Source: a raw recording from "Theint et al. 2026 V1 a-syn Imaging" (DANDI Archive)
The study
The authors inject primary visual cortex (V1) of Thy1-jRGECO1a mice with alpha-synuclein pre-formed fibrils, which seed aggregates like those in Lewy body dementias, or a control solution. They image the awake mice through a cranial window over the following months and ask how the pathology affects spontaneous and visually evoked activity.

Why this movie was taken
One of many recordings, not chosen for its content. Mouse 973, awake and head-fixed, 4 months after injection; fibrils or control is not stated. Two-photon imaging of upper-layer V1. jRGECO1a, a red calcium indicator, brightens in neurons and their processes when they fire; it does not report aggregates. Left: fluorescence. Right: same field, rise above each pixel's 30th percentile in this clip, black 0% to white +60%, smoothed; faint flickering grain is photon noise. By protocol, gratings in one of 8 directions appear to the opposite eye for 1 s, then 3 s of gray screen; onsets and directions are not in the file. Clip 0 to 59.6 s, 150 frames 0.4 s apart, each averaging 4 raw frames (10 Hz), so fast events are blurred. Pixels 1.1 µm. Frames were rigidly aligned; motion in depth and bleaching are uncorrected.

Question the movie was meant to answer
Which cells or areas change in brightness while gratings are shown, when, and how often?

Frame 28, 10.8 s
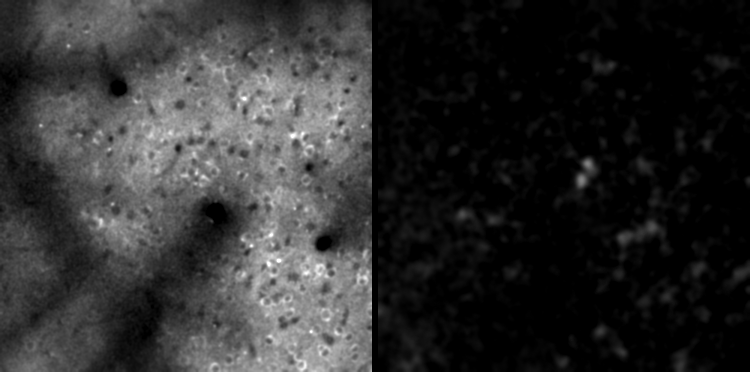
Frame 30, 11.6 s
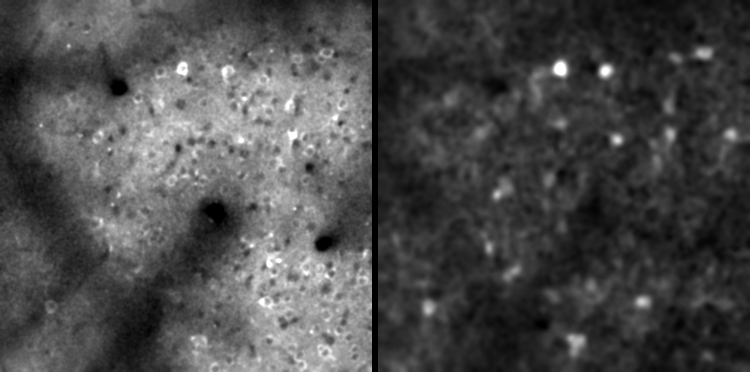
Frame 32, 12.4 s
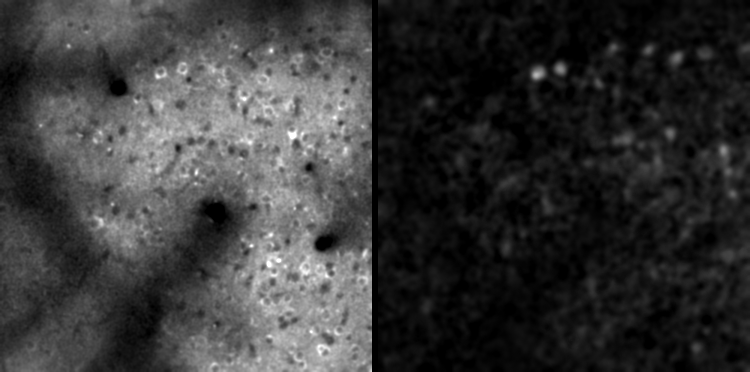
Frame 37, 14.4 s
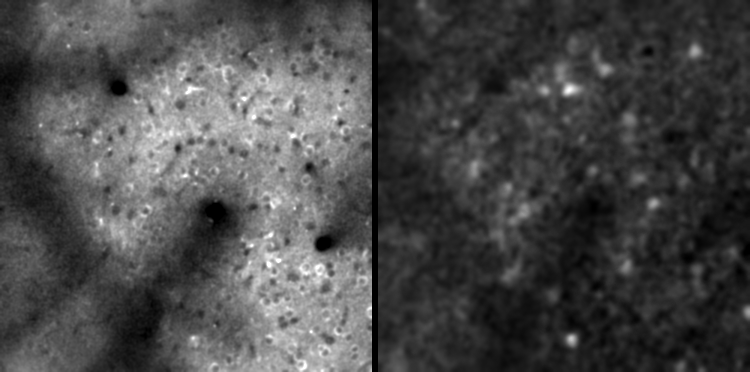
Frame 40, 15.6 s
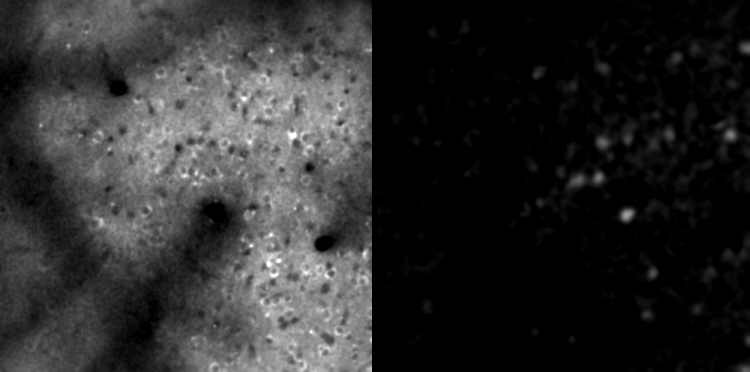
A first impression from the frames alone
The neuron left of the vessel brightens at matching positions of a 32 s sequence, in trials without the large neuropil rise. This cell stands out at 6.8 and 38.8 s, 32.0 s apart, and at 26.8 and 58.8 s, also 32.0 s apart. In these frames the neuropil is near floor or only weakly raised, so the pairing is largely independent of the large rises and supports a repeating stimulus order. It is imperfect: the 50.8 s event has no reported partner at 18.8 s, and amplitudes differ (about 53% against 30%). Two preferred positions 5 trials apart could be an orientation-selective cell seeing both directions of one axis, but only if the sequence places them there, which is a guess.

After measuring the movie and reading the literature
Neuron repeats the same responses every 32 seconds
One visual-cortex neuron lit up at the same four points of a 32-second cycle on both passes seen, which fits a fixed, repeating order of eight moving-stripe pictures in this mouse, although the order itself was not recorded in the file.

A mouse watched gratings that came on every 4 s. The first reader saw a neuron beside a vessel light up at moments 32 s apart, the length of eight trials, and proposed that the order of gratings repeats. The decisive check, against logged onsets and directions, cannot be run: they are not in the file, and the clip holds less than two cycles.

The neuron is real. It is a clean ring that brightens alone, eight times, at about 7, 15, 19 and 27 s and again at 39, 46, 51 and 59 s. All four positions of the first pass recur. The 50.8 s event, said to lack a partner, has one at 18.8 s. A fourth pair was missed, and it begins in strong field-wide rises, so the title holds for three pairs of four. The two passes agree (r=0.95, p=0.003, seven positions), but this is the best of 150 sites. Removing surround components weakens the result (r=0.79, p=0.027) and nearly abolishes the 18.8 s event.

The rest of the field carries the argument. With everything within 60 px of the cell left out, 9 of 14 trials most resemble the trial eight places away. In a second recording of the same field it is 5 of 14, still beyond order shuffles. Those windows were chosen from the data, and other phases fail. A test with no windows and no choice of active sites, on 841 grid points, still peaks at 32.0 s in both recordings, while two black-screen movies do not. Sites matched between the two recordings share one profile, offset by 1.6 s. Averaging, baseline and splicing cannot create this.

In two other mice the repeat is not shown at any phase. The claim is therefore limited to two recordings of one field in mouse 973. Their failure may reflect weak signals or another order; I cannot tell which.

What is seen is a repeat at eight-trial spacing. That positions are grating directions is inferred from the protocol. The guess of two positions, opposite directions of one axis, fails as stated, because the cell answers at four. They could be two axes, but that pairing was chosen afterwards and is unstable.

The biology is ordinary. Tuned, repeated responses to eight directions were published for this mouse line. The source preprint could not be read, the injection is not stated, and nothing here bears on alpha-synuclein.

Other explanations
1. Random trial order, with matches by chance (about 4%). For: the cell was chosen by eye and 4 hits in 7 shared positions match by chance in 1 of 35 (arithmetic); the population test fails in mice 904 and 122. Against: two 973 movies show it and share one profile.
2. Plane shift or focus (about 3%), including stimulus-locked movement. For: surround components remove much of the trace. Against: the soma brightens alone; correlation with sharpness -0.17 and template match 0.07. Depth motion was not measured directly.
3. Neuropil contamination (about 3%). For: the 14.4 and 46.4 s pair starts in field rises. Against: the other three pairs do not, and 58.8 s is the largest with local neuropil at +0.003.
4. Processing (<1%). Averaging 4 raw frames blurs timing to 0.4 s but cannot make a 32 s repeat; the fixed 30th-percentile baseline is one value per pixel; the left panel alone gives the result. Spliced frames: fine-grain correlation 32 s apart averages 0.008 (largest 0.10), and two spontaneous movies with the same processing are flat.
5. Internal 32 s rhythm (about 1%). Absent in both spontaneous movies, though the same-mouse one is another month and another field.

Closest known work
Nearest: PMC6181368 (passages opened). Same: Thy1-jRGECO1a mice, two-photon V1 layer 2/3, 8 grating directions, single cells with tuned responses over 5 trials. Differs: anaesthetised mice, directions known. Left as new: nothing biological; only that a repeating order can be seen in raw movies without stimulus logs.
PMC6448874 (passages opened): two-photon V1, 8 directions, tuned cells; order pseudo-random in each repetition, unlike here.
PMC7092962 (passages opened; a search for DSI found no match): responsiveness and orientation/direction selectivity with depth in layer 2/3.
PMC8643497 (not opened; abstract opening): cortical dysfunction after alpha-synuclein seeding; not this test.

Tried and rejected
First trial windows, set by mean response above pre-window, were weak: p=0.005 main, 0.16, 0.29 and 0.21 in the other grating movies. Windows set from the peak of squared positive signal gave 10/14 main and 5/14 rec_16236316, but p=0.97 and 0/14 in 904, p=0.20 and 2/12 in 122. Because the window mattered, I swept all 10 phases: 904 and 122 fail at every phase (lowest p 0.38 and 0.20). Active-site lag curves had suggested a hint in 904 (0.092 at 32 s, but 0.089 at 44 s and 0.088 at 12 s) and 122 (0.056 at 31.6 s); on the unselected grid 904 is 0.037 against 0.036 at 12 s, and 122 has no 32 s peak (0.011). Not counted as repeats. A shared order across mice was not found. The cell in rec_16236316: one 0.21 event at 30.4 s near its place, where several were expected; ring not in plane.

